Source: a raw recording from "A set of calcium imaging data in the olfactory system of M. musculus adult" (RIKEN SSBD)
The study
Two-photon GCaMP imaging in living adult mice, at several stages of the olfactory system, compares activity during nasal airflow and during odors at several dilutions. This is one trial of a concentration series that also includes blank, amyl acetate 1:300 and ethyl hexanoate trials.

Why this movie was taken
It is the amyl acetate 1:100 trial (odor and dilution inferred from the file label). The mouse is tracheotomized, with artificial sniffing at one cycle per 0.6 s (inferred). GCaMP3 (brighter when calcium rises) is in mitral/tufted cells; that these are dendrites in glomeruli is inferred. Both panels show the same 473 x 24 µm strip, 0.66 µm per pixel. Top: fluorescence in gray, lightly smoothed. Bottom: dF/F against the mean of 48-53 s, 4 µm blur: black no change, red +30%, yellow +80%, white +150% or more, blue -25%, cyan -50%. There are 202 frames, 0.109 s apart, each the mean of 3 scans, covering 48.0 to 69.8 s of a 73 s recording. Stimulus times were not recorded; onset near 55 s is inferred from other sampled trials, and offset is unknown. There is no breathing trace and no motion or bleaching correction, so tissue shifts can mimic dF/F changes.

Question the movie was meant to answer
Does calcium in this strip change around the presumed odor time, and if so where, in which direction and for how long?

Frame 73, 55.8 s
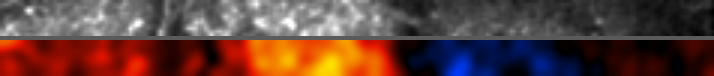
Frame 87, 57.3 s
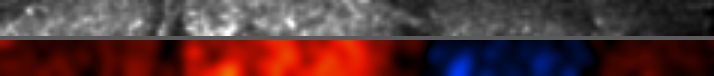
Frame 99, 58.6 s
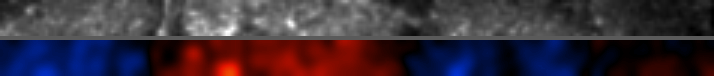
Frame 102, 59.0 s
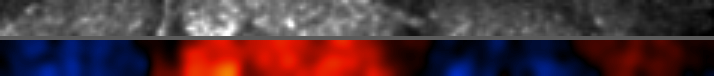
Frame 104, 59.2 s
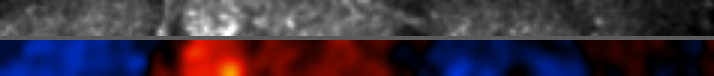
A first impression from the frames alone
Tufts switch from sniff-paced excitation to sustained suppression while a neighboring glomerulus is still being driven, and are released as it stops. Seen: left tufts rise to about 50% at 56.0 s. Their pulses then run down within about four sniffs, cross baseline near 58.0 s, and sit 7-13% low until about 61.0 s. Over the same time the first glomerulus keeps pulsing with a slower decline. The left tufts regain baseline within about 0.2-0.3 s at 61.2 s, when the first glomerulus fails its pulse. Known: interneurons inhibit both sensory axon terminals and tufts, and suppressed mitral/tufted calcium often accompanies reduced glutamate input. Inferred: a slowly recruited inhibition, or loss of airflow-driven release while odor is present, reverses the sign of the response without a change in odor. A passive after-effect of the early burst would fade gradually, so the sudden release suggests the suppression was being actively maintained. The rise then fall recurs at the lower dilution, according to the summary.

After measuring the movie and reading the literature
Odor excites, then quiets, one patch of dendrites
In one patch of mouse smell-relay dendrites, a fruity odor caused a few strong pulses and then, in both trials at two strengths, pushed activity below its airflow-driven resting level until a sudden recovery that probably marks the odor going off, not a neighboring patch falling silent.

The test that would settle this, release against a recorded and varied odor offset, cannot be run: no valve or airflow traces exist, and there is one mouse with one trial per condition. What follows concerns one patch of dendrites.

These mitral/tufted dendrites pulse with the artificial sniff before odor (0.6 s), so baseline is an airflow-driven level, not silence. Amyl acetate 1:100 drives the left tufts to +49% near 56 s; pulses run down over about four sniffs, cross zero near 58 s and average -9.9% over 59-61 s, with pulses at 44% of baseline size. None of 371 overlapping blank and pre-odor windows is as extreme in mean or pulse size. Meanwhile the neighbor, G2, still pulses above baseline. Between 61.0 and 61.3 s the tufts jump from -10.8 to +3.1%, although cycle means stay slightly low. The unblurred gray panel shows the same, and tissue drift outlasts the recovery; focus change in z is not excluded.

The pattern occurs in 2 of 2 amyl acetate trials, weakly at 1:300, where pulse size (0.63) is clear but the mean (-5.2%) only just leaves the null. It is absent in 1 of 1 blank and in 2 of 2 ethyl hexanoate trials, which excite the same tufts for seconds. Simple exhaustion or an indicator after-dip is therefore unlikely.

The proposed link to the neighbor fails in 1 of 2 trials: at 1:300 G2 gives its largest late pulse on the very sniff that releases the tufts and falls only on the next. Presumed odor offset fits better. G3 regains a larger pulse near 61 s in 3 of 3 punctual odor trials, and in Eh300 a late start goes with a late end. Against this, ethyl hexanoate excitation of L outlasts that time, and G3 in Aa100 is a weak marker. 'Suppression only while odor is present' is not general either: G2 pulses stay at 0.21-0.52 of baseline after presumed offset in 4 of 4 odor trials.

The mechanism is untested. Reduced airflow-driven input is enough to shrink pulses and lower the mean; bulb inhibition remains possible. The nearest paper opened, PMC8059884, reports adapting and biphasic input to these dendrites, with suppressed calcium nearly always matched by suppressed glutamate. What is left is a one-sniff recovery of airflow-locked pulses and an odor-dependent reversal in one patch. The likely source, Iwata et al. 2017, was not readable and may plot these trials. I rate this a new case of a known kind.

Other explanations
1. Neighbor stopping causes the release (about 7%). For: in Aa100 G2 peaks fall 18.6 to 8.4% on the release sniff. Against: in Aa300, 1 of 2 trials, G2 gives its largest late pulse (11.5% after 3.9%) on that same sniff, and falls to -1.9% only on the next. One trial, so strong but not final.
2. Intrinsic after-effect of the burst or indicator after-dip (about 7%). Against: 0 of 2 ethyl hexanoate trials show in-odor L suppression although pulses reach about 42% for seconds; release is abrupt. For: the Aa100 first peak is slightly higher (49%).
3. Motion, focus, bleaching or baseline drift (about 5%). Against: drift outlasts release, blank lacks it, L and G2 move oppositely. z focus not excluded.
4. Bulb inhibition of the tufts as main cause (about 30%). Fits slow recruitment and fast release; calcium alone cannot separate it from reduced input.
5. Weaker artificial airflow during odor as sole cause (about 7%). For: pulses shrink in L, G3 and, in ethyl hexanoate, G2; L has a blunted pulse at onset. Against: L pulses double in ethyl hexanoate, and after 61 s G2 pulses stay at 0.21-0.52 in Aa100, Aa300 and Eh900 while L and G3 recover.

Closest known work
Nearest: PMC8059884 (opened, passages). Same: glutamate and calcium at mitral/tufted tufts show adapting, suppressive and biphasic responses across inhalations, concentration-dependent; biphasic glutamate in 3.5% of glomerulus-odor pairs; suppressed calcium nearly always accompanied by suppressed glutamate. Left as new: loss of the airflow-locked pulse and its return within one sniff; not in the passages read, and the paper was not read in full.
PMC6597857 (opened, passages): artificial inhalation, mitral/tufted calcium, odor- and clean-air-linked suppression. Differs: single-inhalation averages of cells.
PMC7335155 (opened, passages): inhibitory odor responses in sensory neurons; a peripheral origin is possible. Differs: sensory neurons, mixtures.
PMC3610170 (opened, passages): mitral/tufted GCaMP2 dynamics; nothing specific to this in the passages read.
PMC4585128 (abstract only): habituation after 30 s odor reflects reduced peripheral input.
PMC5890244 (abstract only): sister mitral/tufted cells show diverse excitation and inhibition.

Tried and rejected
Rejected: motion, blur or averaging (gray panel agrees), neighbor-stop trigger (Aa300), burst after-effect (ethyl hexanoate trials). Failed: a registration script; searches for depolarization block and the source paper.
Went against my reading: Aa300 mean suppression (-5.2%) barely exceeds the null (-5.1%) and its low point equals the blank's; cycle means after release are still -4 and -2% and dip to -6%; G3 in Aa100 is no smaller in pulse than the blank at 59-61 s and falls back afterwards; L in ethyl hexanoate outlasts presumed offset by about 1.5 s (Eh900) and 3 s (Eh300); the Eh900 step at 61.1 s is within its baseline range (4.1 against 6.8); G2 stays reduced after offset in 4 of 4 odor trials.
Not testable: release against odor duration, since only windows near 6 s exist.

